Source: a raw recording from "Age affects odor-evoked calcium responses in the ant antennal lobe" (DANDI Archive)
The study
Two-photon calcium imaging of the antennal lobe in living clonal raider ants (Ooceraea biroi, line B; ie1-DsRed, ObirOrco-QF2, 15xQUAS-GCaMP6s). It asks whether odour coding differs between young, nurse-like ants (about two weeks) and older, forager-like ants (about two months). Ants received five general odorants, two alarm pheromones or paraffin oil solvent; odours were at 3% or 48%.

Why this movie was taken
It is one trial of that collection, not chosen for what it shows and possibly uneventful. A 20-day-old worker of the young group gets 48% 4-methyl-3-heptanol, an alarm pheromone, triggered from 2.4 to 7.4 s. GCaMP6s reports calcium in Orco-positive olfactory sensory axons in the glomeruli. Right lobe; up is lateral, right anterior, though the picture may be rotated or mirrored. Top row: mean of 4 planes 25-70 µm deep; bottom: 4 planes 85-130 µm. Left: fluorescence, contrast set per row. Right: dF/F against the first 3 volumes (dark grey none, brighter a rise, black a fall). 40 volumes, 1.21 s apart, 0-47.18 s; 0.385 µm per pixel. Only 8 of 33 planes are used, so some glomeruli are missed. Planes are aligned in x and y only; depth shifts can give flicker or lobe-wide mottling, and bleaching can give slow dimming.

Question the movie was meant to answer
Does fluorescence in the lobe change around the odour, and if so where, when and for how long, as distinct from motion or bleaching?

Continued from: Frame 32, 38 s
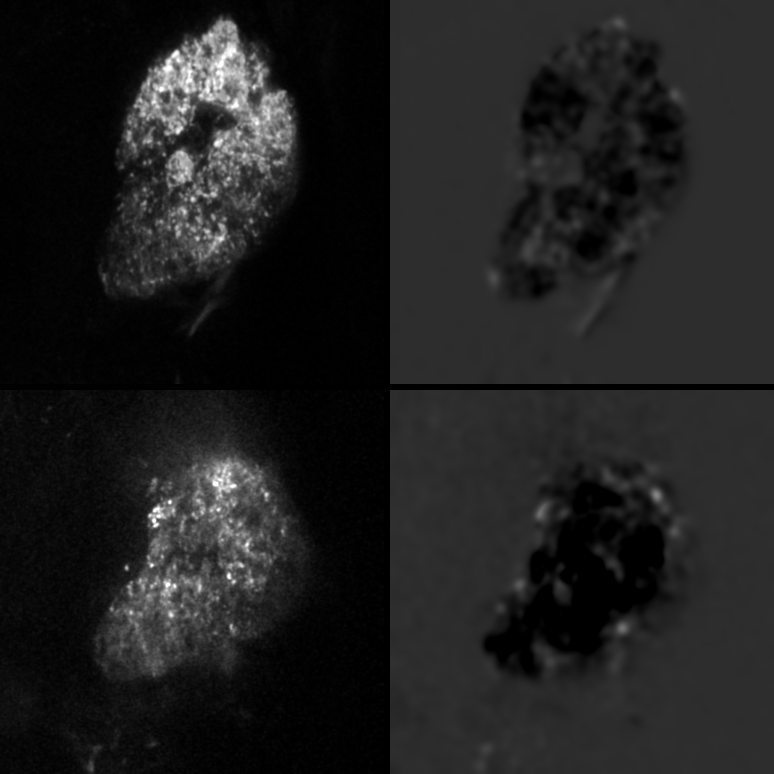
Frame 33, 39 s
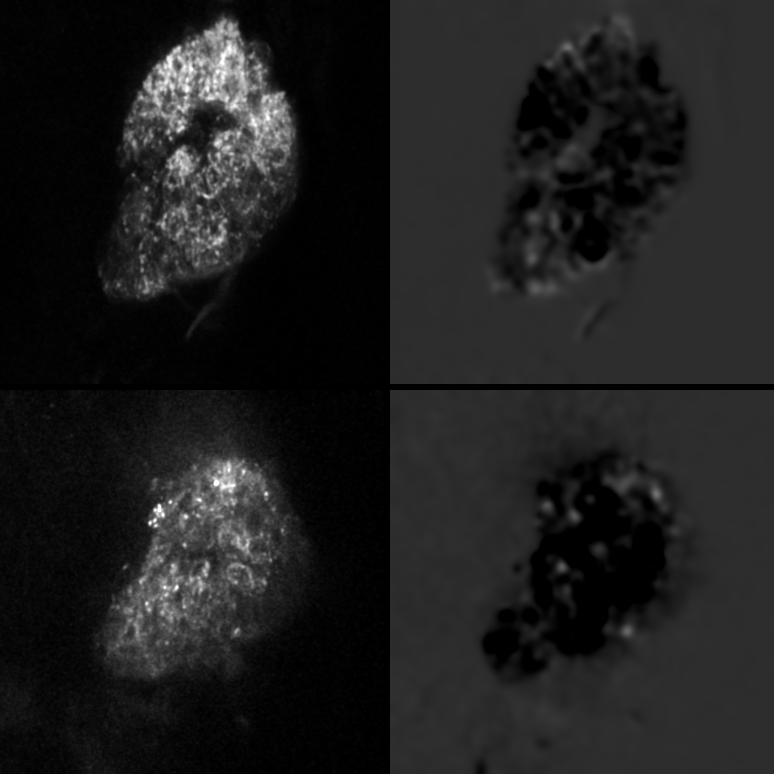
The sensory axons show no renewed odour response about 32 s after the trigger ended, and the posterior-medial territory stays close to baseline; within one volume, a different section through the glomeruli has probably moved into view. Ring-like outlines replace scattered puncta in the medial half of the shallower planes and the anterior half of the deeper ones. In other Hymenoptera, sensory axons often end mainly in the outer layer of a glomerulus, so a cut through its middle would show a rim around a dimmer core. Firing would brighten terminals without redrawing these outlines.

A round, glomerulus-sized territory at the medial edge of the shallower planes falls sharply, with a thin bright rim, while the posterior-medial tip flips from below to slightly above baseline. The processes medial to the lobe lose their rise and form a dark-bright pair, and the thin structure posterior-medial to the deeper lobe falls again. Such opposite changes fit displacement better than local inhibition. Only weak spots remain where the posterior-medial rise was, too broken up to count as renewed firing.

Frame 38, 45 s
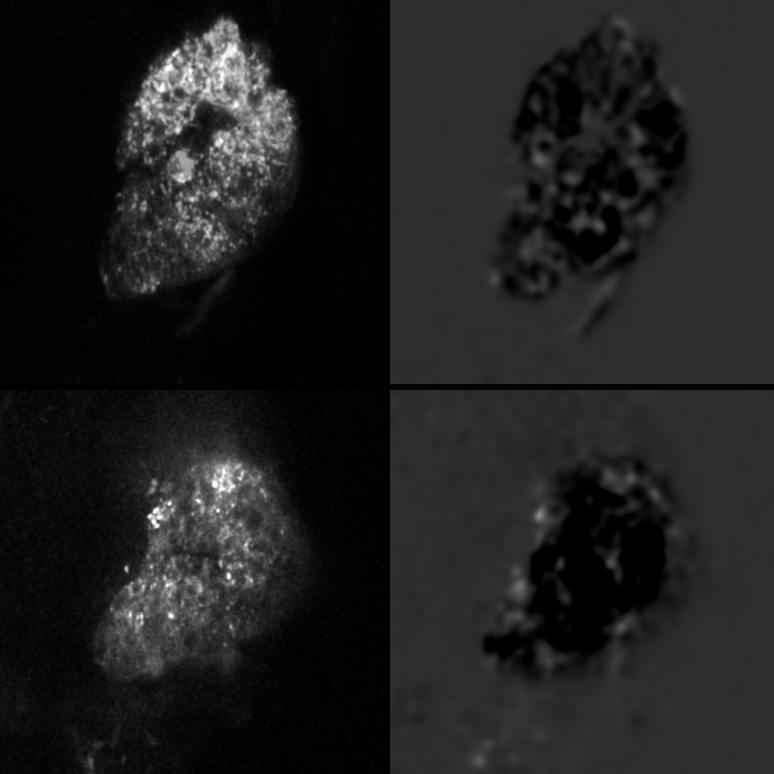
The sensory axons stay without renewed odour response, and at 45 s, almost 38 s after the trigger ended, the brain moves again. From 40 to 44 s the deep fall largely holds, with brief darkening and recovery at its posterior-medial end. In the last 1.2 s step, bright spots spread along the deeper lobe's posterior edge as its outline bulges slightly outward. Labelled fragments also appear beyond the lobe, posterior-medially, while the medial processes shift and their dark-bright pair strengthens. Synchronised firing would not do all this; displacement would.

The compact shallow glomerulus beside the unlabelled gap looks crisp and evenly filled, yet does not stand clearly above its own baseline, so it is probably better sampled rather than newly active. The round medial territory that fell at 39 s partly eases at 41 s, darkens again, then becomes a dark horseshoe around brighter terminals, which fits a changing section better than inhibition. The posterior-medial territory wavers around its baseline, with only weak fragments above it.

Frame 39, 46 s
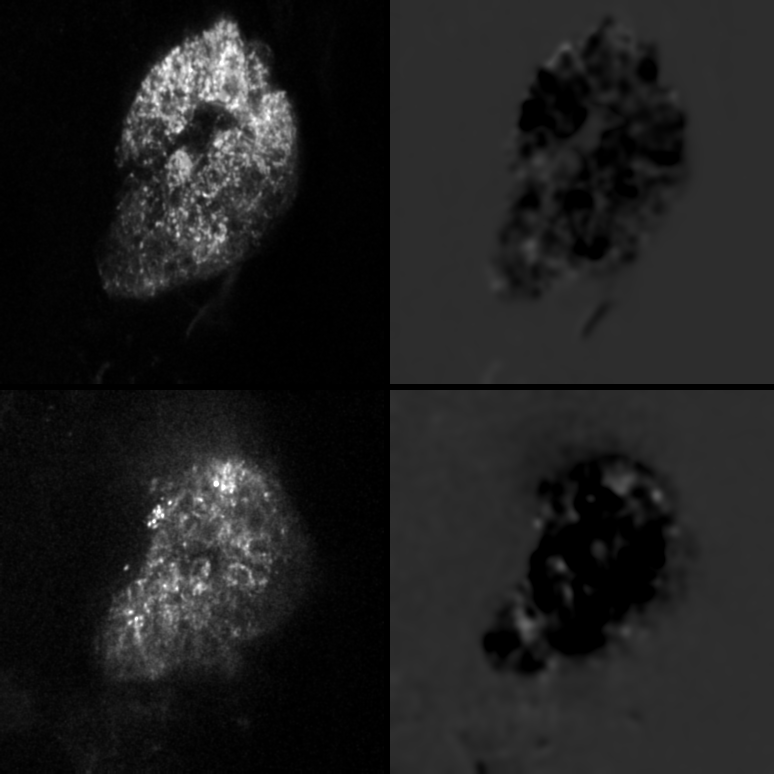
The sensory axons show no renewed odour response almost 39 s after the trigger ended, and in this 1.2 s step the brain has probably shifted in depth again. The labelled fragments posterior-medial to the lobe leave the deeper planes, where a spot falls below baseline. A faint strand appears at nearly the same position in the shallower planes, as expected if that tissue moved between depths.

The lobe changes in the same step. Most of the bright spots along the deeper posterior edge disappear, so they were not a lasting rise, and ring-like glomerular outlines emerge in the lobe's centre. The dark horseshoe in the shallower planes shrinks, while a posterior-lateral territory there darkens, which fits changing sections better than local inhibition. The compact glomerulus beside the unlabelled gap turns granular again, supporting better sampling rather than activity at 45 s. A small deep rise lies between two dark areas posterior-medially, but one volume in moving tissue cannot show renewed firing.

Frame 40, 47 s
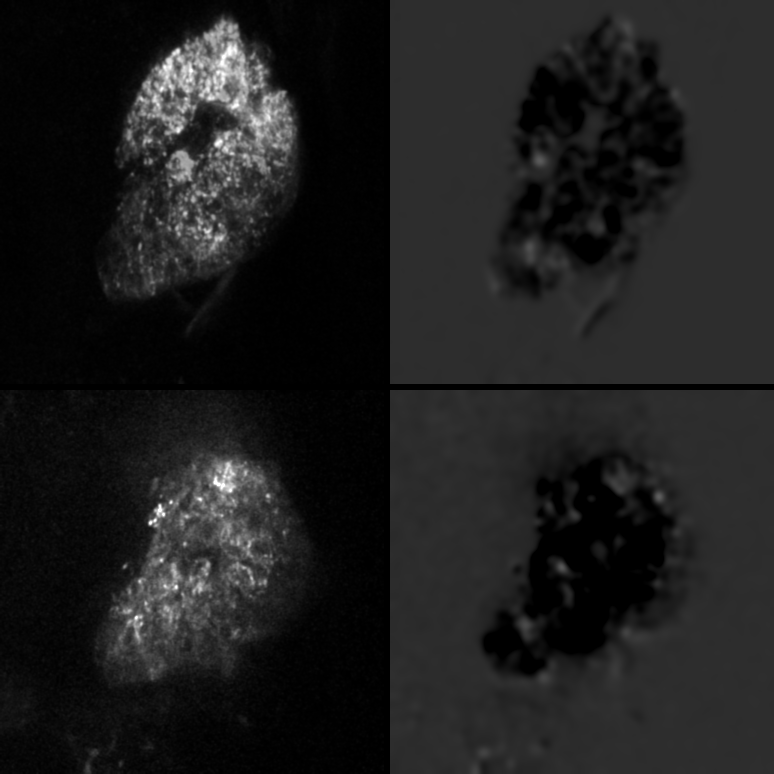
The sensory axons end the trial at rest, almost 40 s after the trigger ended, with the alarm pheromone response long over. In the last 1.2 s the brain probably moves partly back toward its 45 s position. The labelled fragments posterior-medial to the lobe return to the deeper planes as the strand in the shallower planes disappears, and the compact glomerulus beside the unlabelled gap becomes crisp again. Its sharpness therefore follows tissue depth, not firing. A second thin process also appears medial to the lobe.

The deeper fall stays nearly lobe-wide, and the small deep rise seen at 46 s mostly fades. The posterior-medial territory is close to its starting level, with a few weak spots.

Across the trial, that territory gave the only glomerulus-sized, sustained rise: up at 10 s, about twice baseline at 13-15 s, and back to rest by 38 s. Sudden dips on the way were motion, but the rise itself was probably axons of one receptor type, or a tight pair, responding to the alarm pheromone. Other responses may have been masked or lain in unsampled planes.

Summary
Olfactory sensory neurons in the antenna carry odour signals to antennal lobe glomeruli, where their axons excite projection neurons and local interneurons. GCaMP6s under Orco control reports calcium in these axons, the lobe's input. Before the trigger (0-1 s) the axons were at rest, with only weak, sign-flipping mottling. During the trigger (2.4-7.4 s) no glomerulus-shaped rise stood out; signal fell instead, most in the deeper planes. At 10 s one compact posterior-medial territory, roughly 8 µm across, rose at both depths. It reached about twice baseline in the shallower planes at 13-15 s, held to 17 s, then declined in steps, with dips at 18, 25 and 28 s, to reach rest by 38 s. This is most likely a sparse response of one glomerulus or a tight pair to the alarm pheromone. Depth movement, clearest when labelled fragments left and re-entered the deeper planes at 45-47 s, explains most other changes, over a slow lobe-wide dimming.

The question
Yes, probably. Fluorescence rises in one posterior-medial glomerulus or tight pair from about 10 s, 2.3 s after the trigger ended, and fades by 33-38 s. Motion is a poor explanation: at 10-17 s the rest of the shallower lobe closely matches volumes from 0-6 s, when this territory was at baseline. A second trial of this ant with the same odour brightens the same place at 10 s, also to about 1.7 times baseline, whereas its ethanol trial shows nothing there. Another young ant given this pheromone brightens a posterior-medial territory from about 8.5 s. The late start is not fully explained: isopropanol in a different ant raised signal by about 5 s, so these axons may be slow or need more odour. The one-step dips and returns at 18-29 s are motion over the response. The lobe-wide fall, 19% in the shallower and 27% in the deeper planes by 47 s, is not an odour response, because the ethanol trial falls by a similar amount (23%). Without a solvent trial, and with most planes missing, the response is probable rather than proven, and other responding glomeruli may be unseen.

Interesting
1. The posterior-medial axons respond late and for over 20 s. Lingering odour, slow receptor adaptation or a gradual build-up of odour at the antenna could each cause this. In the second trial of this ant, a deep anterior-lateral territory brightened from about 5-6 s, before the posterior-medial one, which hints that the odour had already arrived. I am fairly sure of the delay, not of its cause. Measuring odour at the antenna with a photoionisation detector, and varying the dose, would test it.

2. A compact glomerulus beside the unlabelled gap stays distinct from its neighbours (0, 10, 25, 38 and 47 s). It may receive unusually dense Orco-positive axons, or have high resting calcium. I am confident it is distinct, but not why. Axon counts with a calcium-insensitive membrane label across several ants would separate these.

3. Sensory terminals sometimes form rings around dimmer cores in the deeper planes, notably at 0, 10 and 39 s. Axons may end mainly in each glomerulus's outer layer, leaving the core to other neurons. I am moderately sure of the rings, less of the cause. Electron microscopy, or co-labelling axons with projection neurons, would test it.

